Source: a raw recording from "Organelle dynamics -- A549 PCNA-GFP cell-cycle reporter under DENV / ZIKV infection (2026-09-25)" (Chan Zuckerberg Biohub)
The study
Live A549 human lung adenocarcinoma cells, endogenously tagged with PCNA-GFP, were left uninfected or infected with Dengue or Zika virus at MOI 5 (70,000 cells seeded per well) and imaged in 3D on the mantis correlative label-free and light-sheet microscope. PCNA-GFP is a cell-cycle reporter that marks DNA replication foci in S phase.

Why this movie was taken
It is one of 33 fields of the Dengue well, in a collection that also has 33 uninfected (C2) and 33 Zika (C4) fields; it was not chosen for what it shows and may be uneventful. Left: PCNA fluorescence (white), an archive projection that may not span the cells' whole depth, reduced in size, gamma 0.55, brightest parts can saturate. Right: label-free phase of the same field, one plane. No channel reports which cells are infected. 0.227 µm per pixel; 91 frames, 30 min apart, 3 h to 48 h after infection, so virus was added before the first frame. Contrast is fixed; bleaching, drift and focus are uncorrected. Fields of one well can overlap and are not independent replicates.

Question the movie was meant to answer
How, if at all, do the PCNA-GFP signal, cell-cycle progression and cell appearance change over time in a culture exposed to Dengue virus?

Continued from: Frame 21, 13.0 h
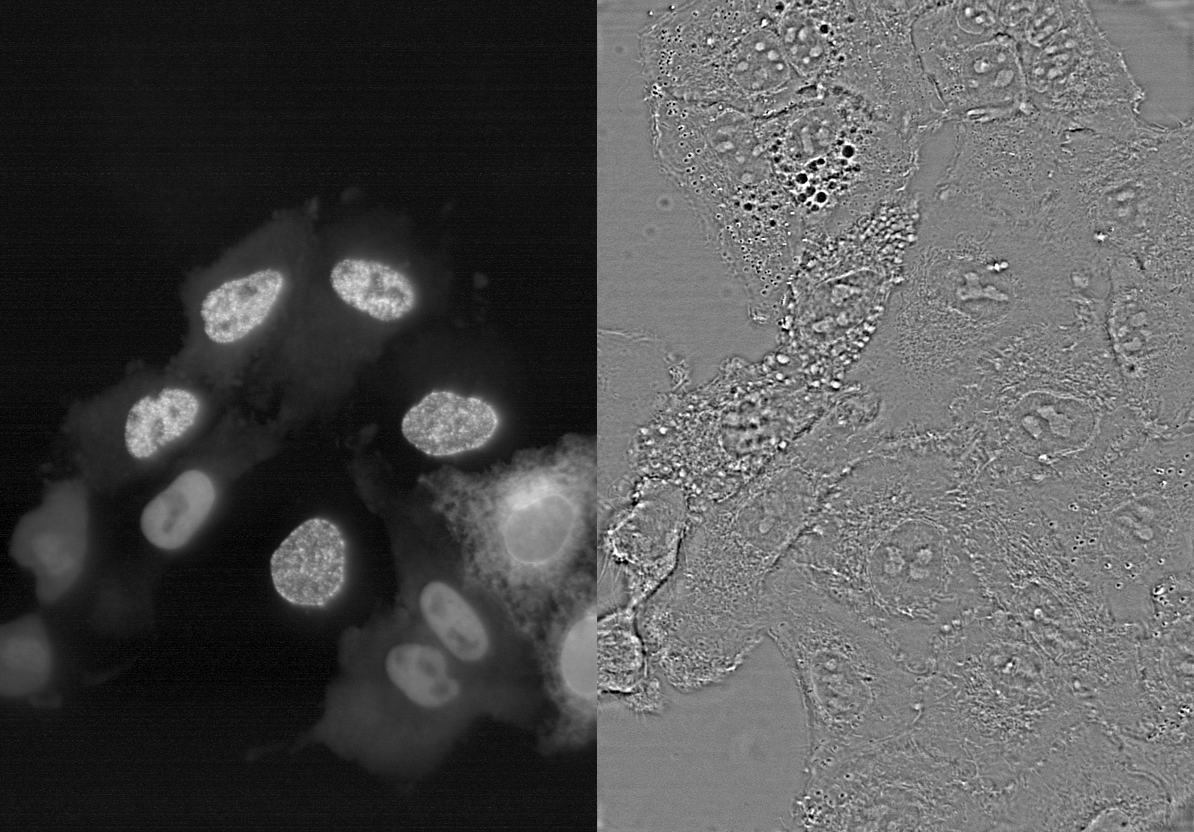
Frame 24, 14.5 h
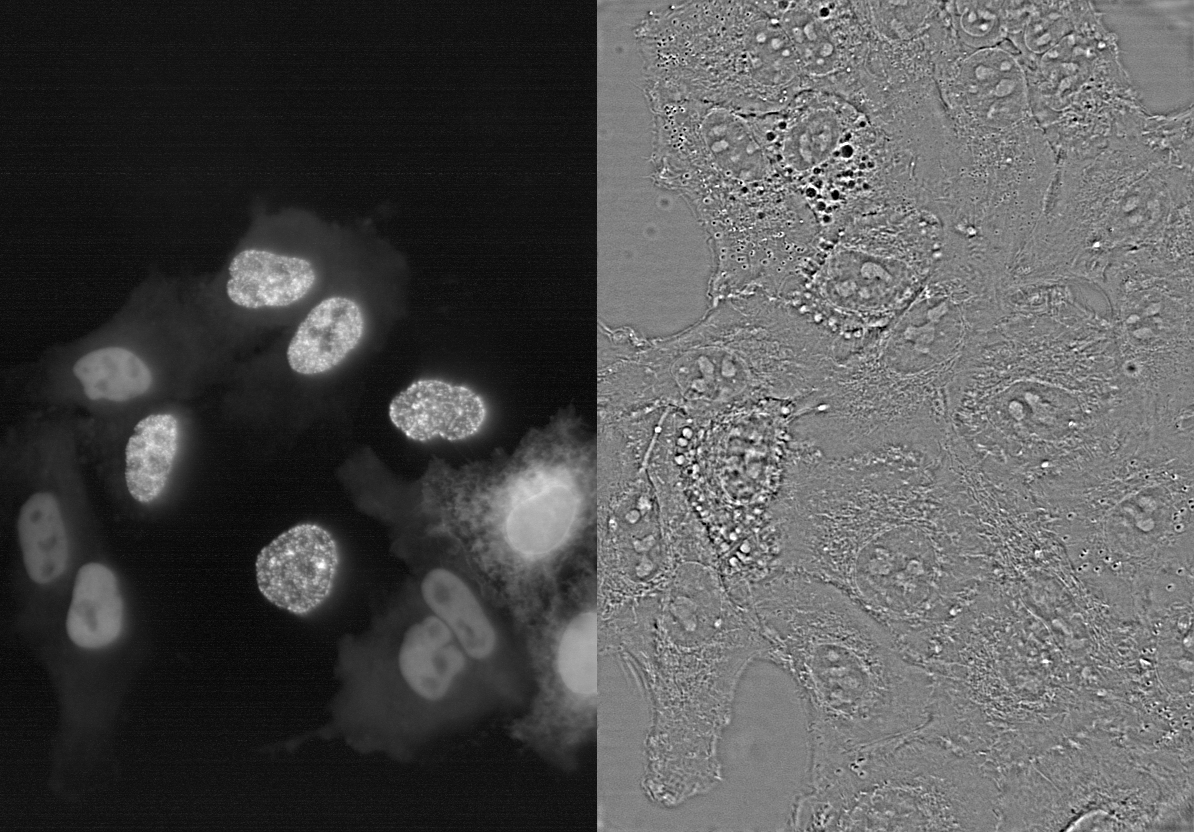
The open-edge cell's daughters rebuild their nuclei and enter G1. At 13.0 h their PCNA is still mostly cell-wide, but by 13.5 h it is nearly sixfold more concentrated in the nucleus than the cytoplasm, so import is rapid once the envelopes re-form. Both flatten by 14.0 h without foci. A thin, straight strand joins them, probably the cytokinetic bridge, suggesting that abscission lags behind nuclear reassembly.

The perinuclear-PCNA cell changes compartment: its nucleus, dimmer than the reticular signal around it since 3.5 h, brightens by about 40% between 13.0 and 14.5 h and nearly matches it, and its neighbour at the field edge fills too. Delayed nuclear import or newly made PCNA could do this; no foci are visible, so S-phase entry is not shown.

The two slower nuclei exchange their fine texture for separated, brighter foci. This fits mid-to-late S, and strengthens the view that they are slow rather than stalled.

The three newborns in S keep dense foci. The upper first-division daughter flattens further, while its sister stays heavily blebbed yet replicating. The smooth second-division sister remains in apparent G1 about nine hours after birth, and the lowest cell's daughters also stay smooth. There is still no evident block, though infection status is unknown.

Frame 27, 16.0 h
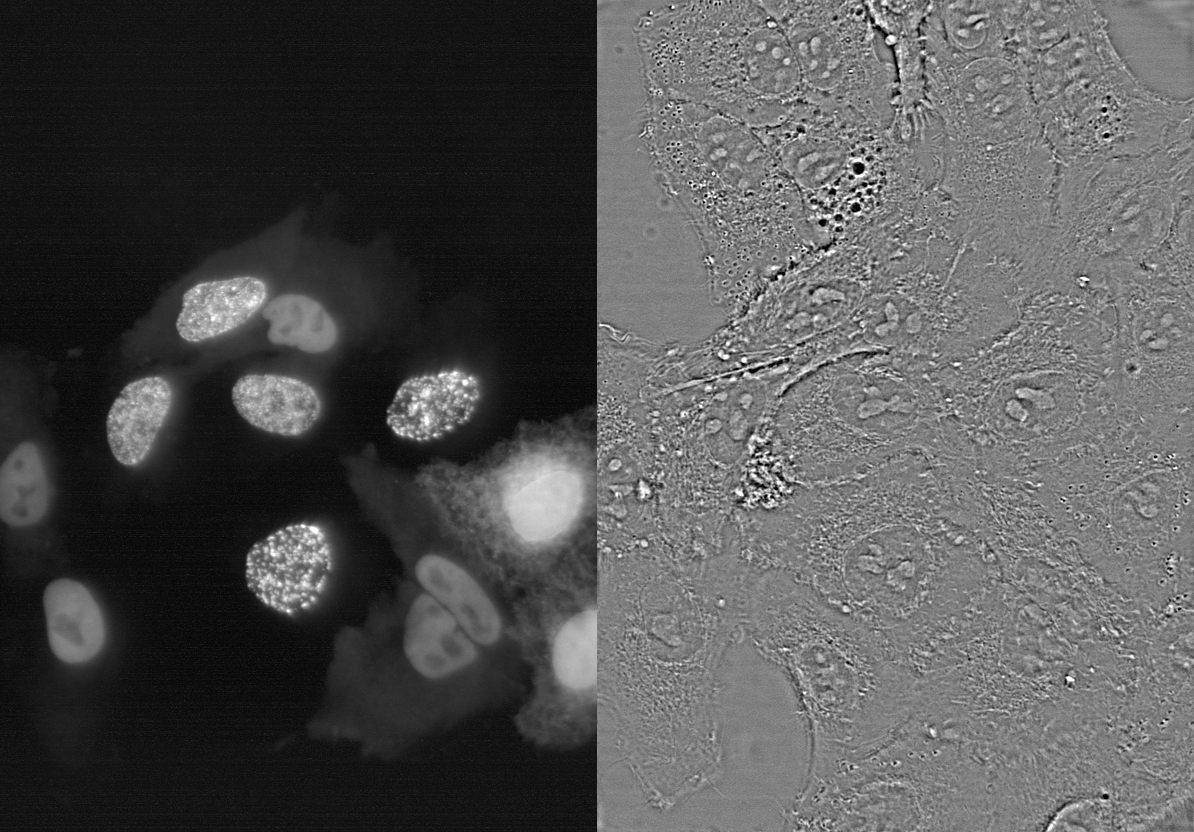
One of the open-edge daughters migrates up between the replicating first- and second-division nuclei within about two hours, less than three hours after its own birth. Its nucleus stays smooth, as in G1, so it is motile without having started replication. The smooth second-division sister stays behind at the lower margin, still without foci after more than ten hours in apparent G1.

The blebbed first-division daughters re-spread, at least for now, which argues against early death. By 15.5 h the upper one stretches into a flat, elongated cell. The lower one loses most of its cover of blebs, and a granular clump beside its flattened nucleus at 16.0 h is probably their remnant. Both kept replicating throughout, so prolonged blebbing was compatible with S phase; its cause is unknown. The upper nucleus gains a sharper PCNA rim, suggesting mid-S, while the lower nucleus and the replicating second-division daughter keep fine foci.

The perinuclear-PCNA cell's nucleus now outshines its surroundings, still without foci. The two slower nuclei reach a late-S-like pattern: bright, separated foci on a depleted nucleoplasm. After at least 13 hours their replication is still progressing. The other open-edge daughter and the lowest cell's daughters remain smooth, as in G1. No block common to all cells is evident.

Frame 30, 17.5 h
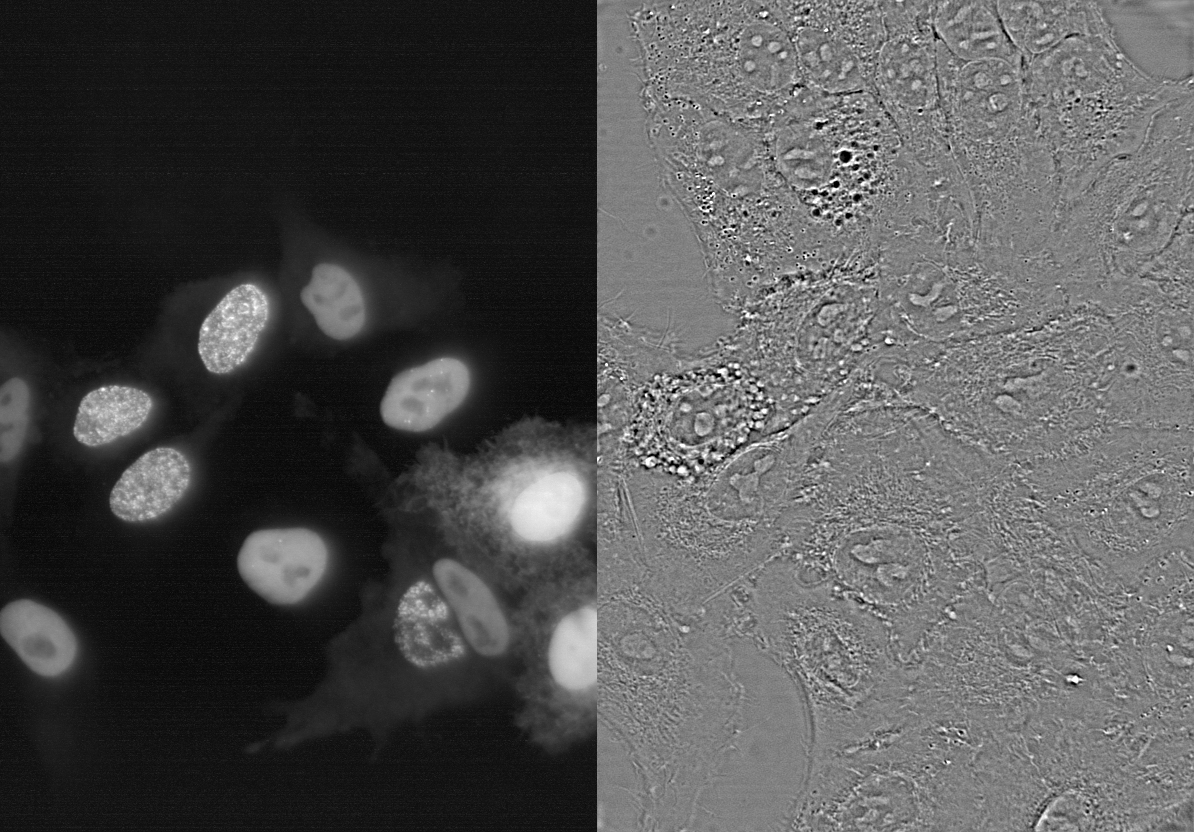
Both slow nuclei finish bulk replication and apparently enter G2. In the broad one, foci thin out on a smooth nucleoplasm by 16.5 h and only tiny spots remain at 17.0 h. Its neighbour concentrates PCNA in large late-S foci at 17.0 h, then becomes smooth by 17.5 h. Having held foci for at least 13.5 and 14 h respectively, both were slow but not blocked.

One of the lowest cell's daughters enters S phase about 6.5 h after birth, with uneven PCNA clusters appearing by 17.0 h and sharpening by 17.5 h. Its sister stays smooth, another case of unequal G1 between sisters. The smooth second-division daughter's G1 now reaches about twelve hours, while its replicating sister migrates past the others with foci intact.

The lower first-division daughter's re-spreading does not last, because blebs cover it again from 16.5 h. Its nucleus is intact and still replicating, so this looks like recurrent cortical contractility rather than execution of death; a link to infection cannot be tested here.

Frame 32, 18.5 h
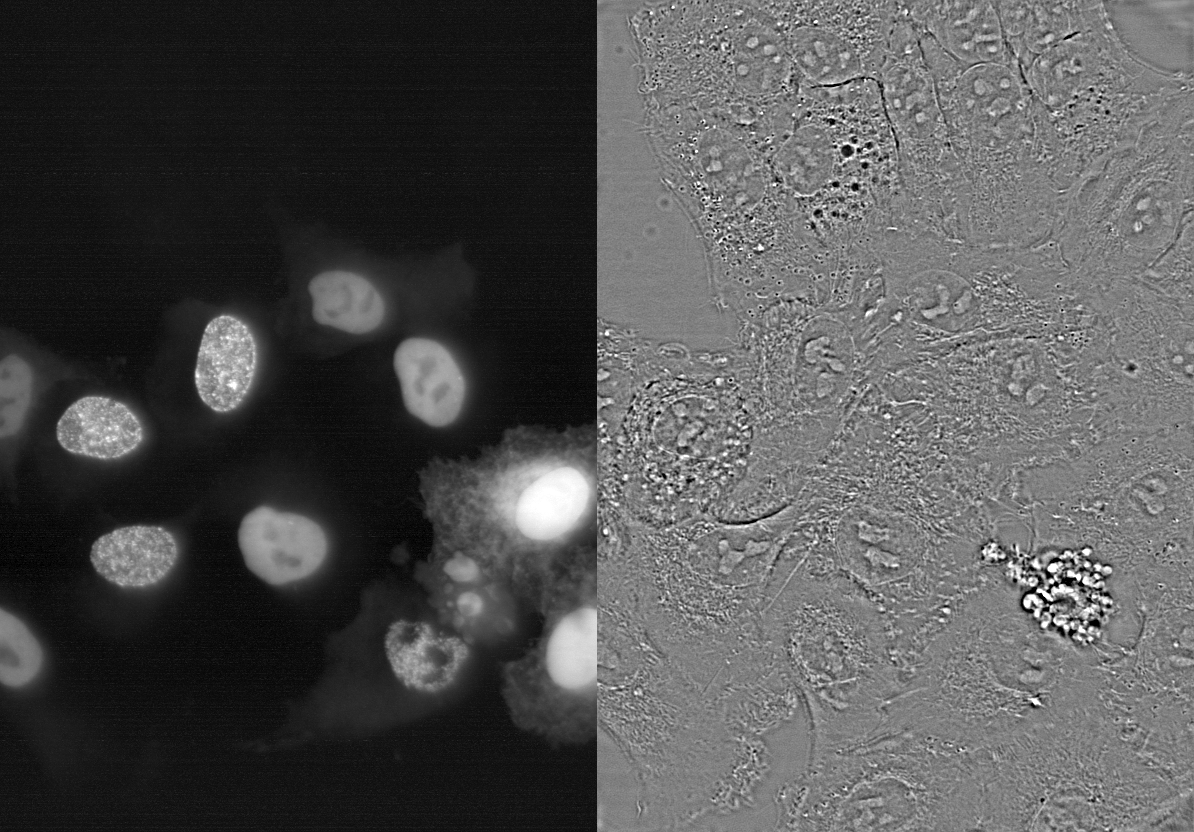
The first death in this field strikes one of the smooth, G1-like nuclei, most likely the non-replicating daughter of the lowest cell, about 7.5 h after birth. Flat with an intact nucleus at 17.5 h, by 18.0 h it has contracted into a mass of blebs and its nucleus has collapsed beside its replicating sister. By 18.5 h PCNA lies in two compact bodies surrounded by faint haze. This fits apoptosis: cortical contraction with nuclear condensation, probably fragmentation. Dengue could contribute, but one death without an infection marker cannot establish that. The sister keeps its foci.

The lower first-division daughter contrasts with this: its nucleus stays intact and replicating, and by 18.5 h it has flattened again with fewer blebs, supporting reversible contractility. Both first-division nuclei gain brighter foci and a clearer rim, suggesting mid-S. The slow nucleus beside the perinuclear-PCNA cell loses its last spots, supporting G2; the broad one remains almost smooth.

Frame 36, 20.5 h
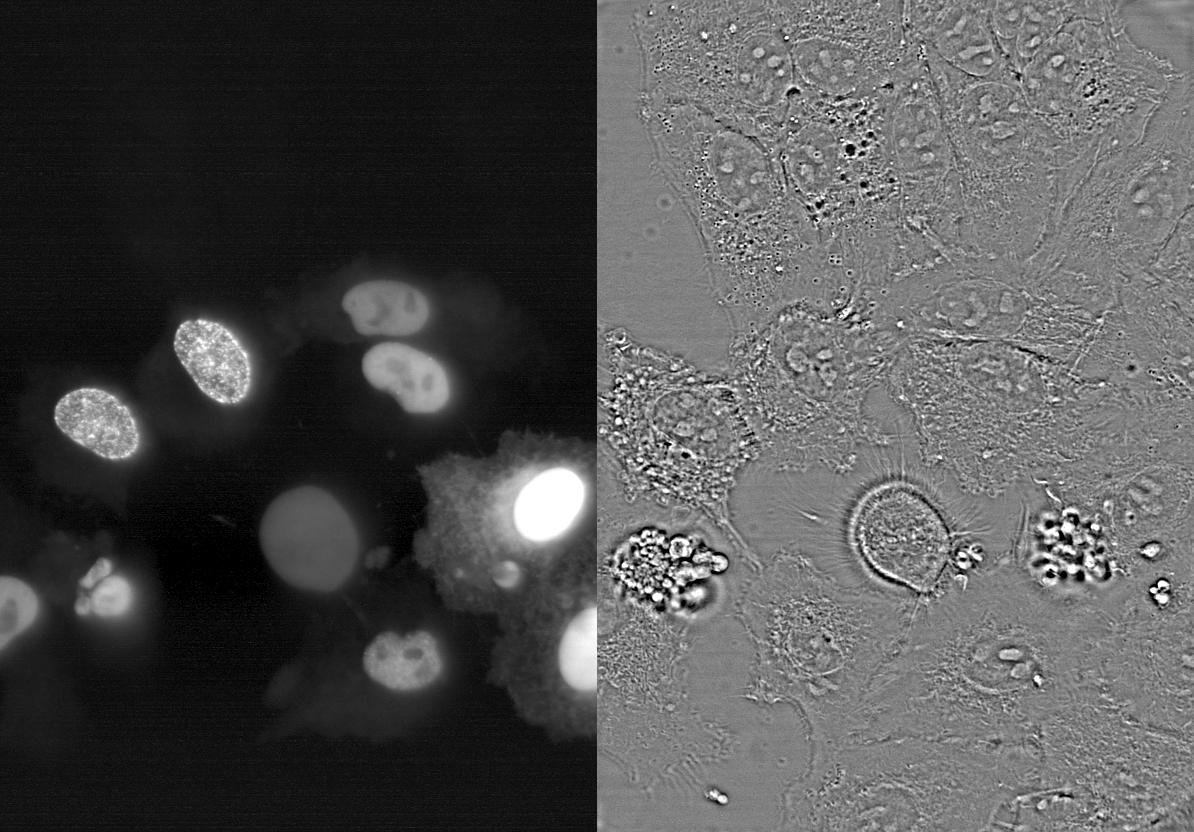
A second cell dies, this time during DNA replication. It is the replicating second-division daughter, about 14.5 h after birth and nine hours into S. Its nucleus is intact with fine foci at 19.5 h. By 20.0 h the cell has contracted into a cluster of blebs around a shrunken nucleus, and by 20.5 h PCNA lies in one compact body and several fragments, as expected of apoptosis. Its sister, still in apparent G1, lies intact beside it. The earlier corpse also breaks up and loses signal. Two deaths within about two hours, one in apparent G1 and one in S, suggest death is not tied to one cycle phase. Dengue may contribute, but neither cell's infection is known.

The broad slow cell enters mitosis: by 20.5 h it has rounded up on retraction fibres, with PCNA diluted throughout. Its smooth stage lasted about 3.5 hours, confirming G2 and showing that a slow S phase did not prevent mitotic entry. The other slow nucleus remains in apparent G2.

Both first-division nuclei sharpen their PCNA rims, supporting mid-S, although the lower one's cell remains blebbed. The once perinuclear-PCNA cell now holds a uniformly saturating nucleus while its reticular signal fades; saturation could hide foci.

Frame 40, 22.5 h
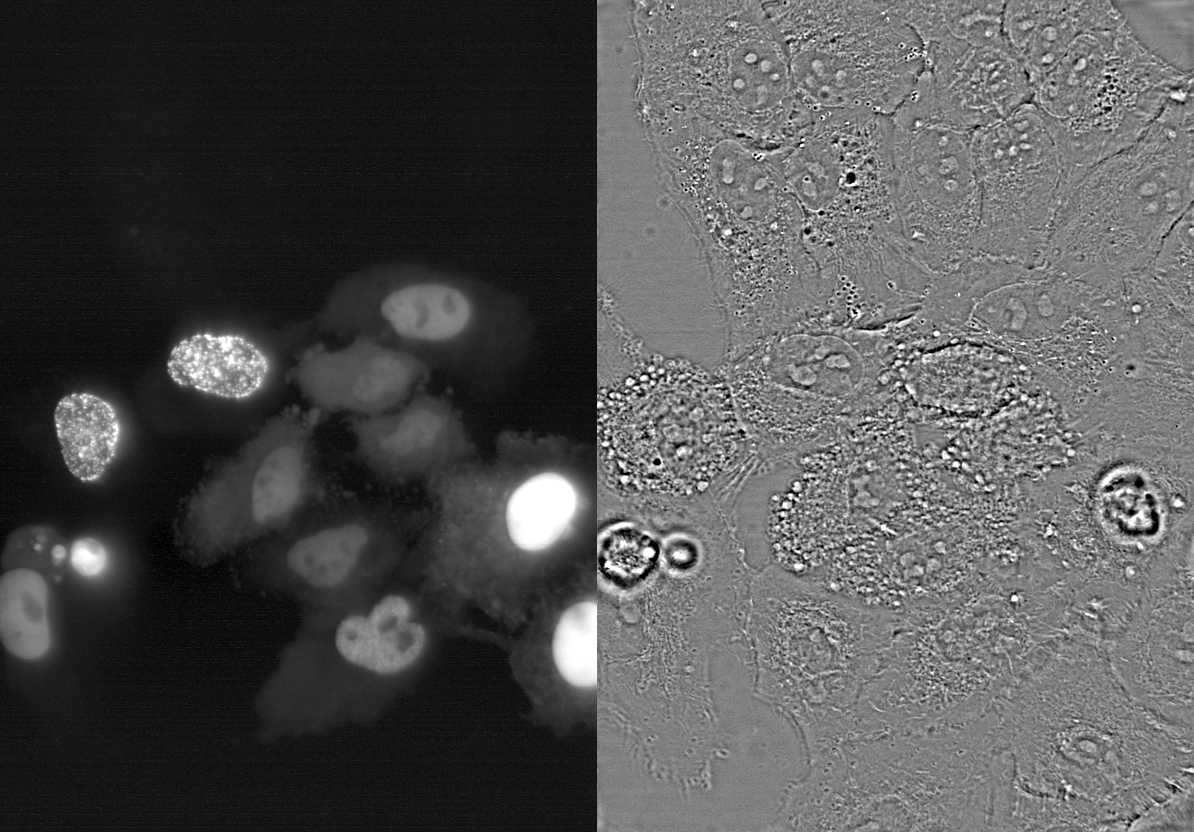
Both slow-replicating cells have now completed mitosis. The broad one splits by 21.0 h. The smooth nucleus that rounds up next is the other slow cell; the smooth nucleus left beside it is the open-edge daughter that migrated there, which has not replicated since birth. At 22.0 h the rounded cell's PCNA is cell-wide except for a faint dark band, probably the metaphase plate excluding it, and by 22.5 h it has divided. That gives a G2 of roughly 4.5 hours, longer than the earlier examples of about 2.5 hours, but not a block. All four daughters are blebbed. The first pair still holds cytoplasmic PCNA 1.5 h after division, although nuclear signal is rising; import is slower than in the open-edge daughters but no slower than in the first two pairs.

A nearly GFP-negative cell in the sheet rounds up at 21.5 h and has probably divided by 22.0 h.

Both first-division nuclei coarsen their foci, advancing through mid-S. The lower one's cell contracts again under prominent blebs, but its nucleus is intact. The S-phase corpse condenses into one PCNA-rich sphere with small fragments, consistent with late apoptosis.

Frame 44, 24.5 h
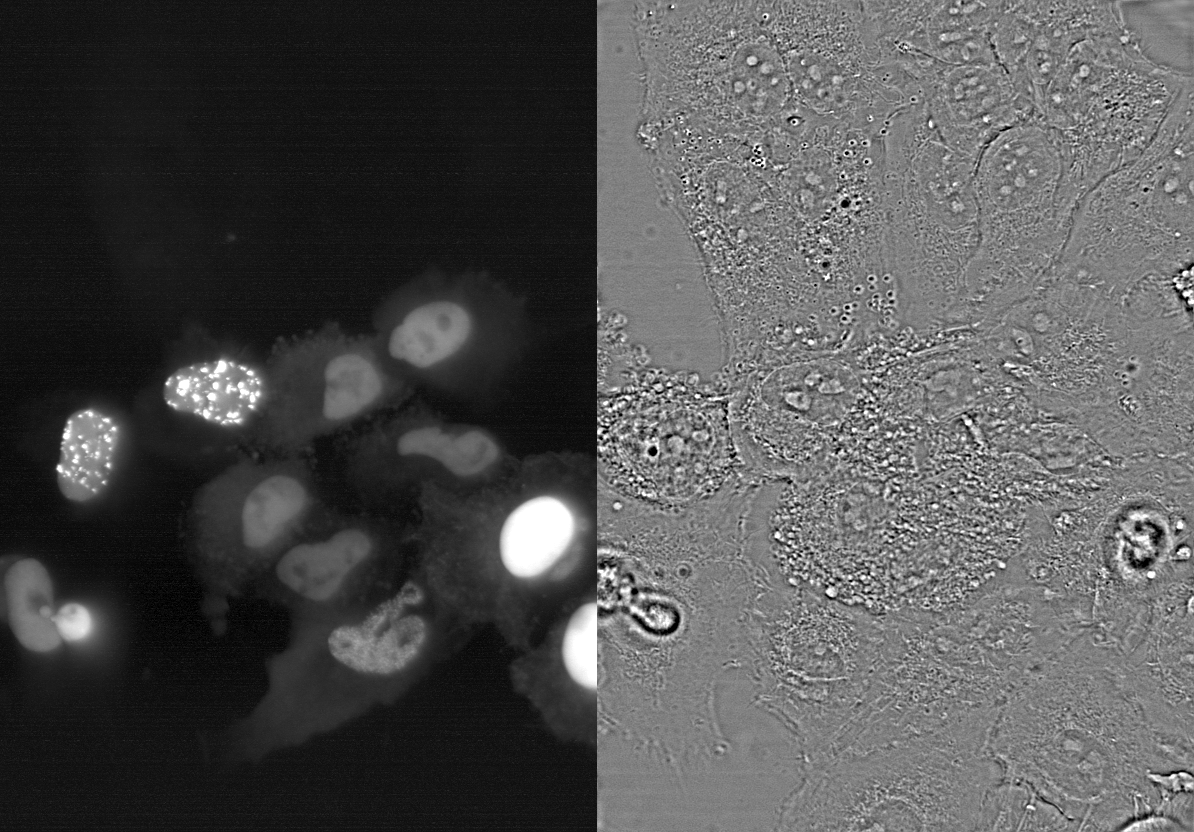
The two first-division daughters go from mid to late S. At 22.5 h dense foci fill both nuclei; by 24.5 h PCNA sits in fewer, larger, well-separated foci as the last heterochromatin replicates. With foci for roughly 14 to 16 hours, they are slow but not stalled, and the lower one still progresses inside a heavily blebbed cell.

The slow cells' four daughters complete most of their nuclear re-import: PCNA becomes clearly nuclear by 23.5 h, and all four stay smooth, as in G1. Import took longer than in the open-edge daughters, and marginal blebs persist while the cells spread.

The lobed nucleus below them is the lowest cell's surviving daughter, about 7.5 hours into S phase and still carrying a granular PCNA texture. From 24.5 h one lobe is drawn into a narrow extension as the cell elongates, suggesting mechanical deformation, although early nuclear damage is possible.

The S-phase corpse remains condensed against the smooth, indented nucleus of its own sister, the second-division daughter now about 19 hours into apparent G1; no uptake is demonstrated. No common block is evident.

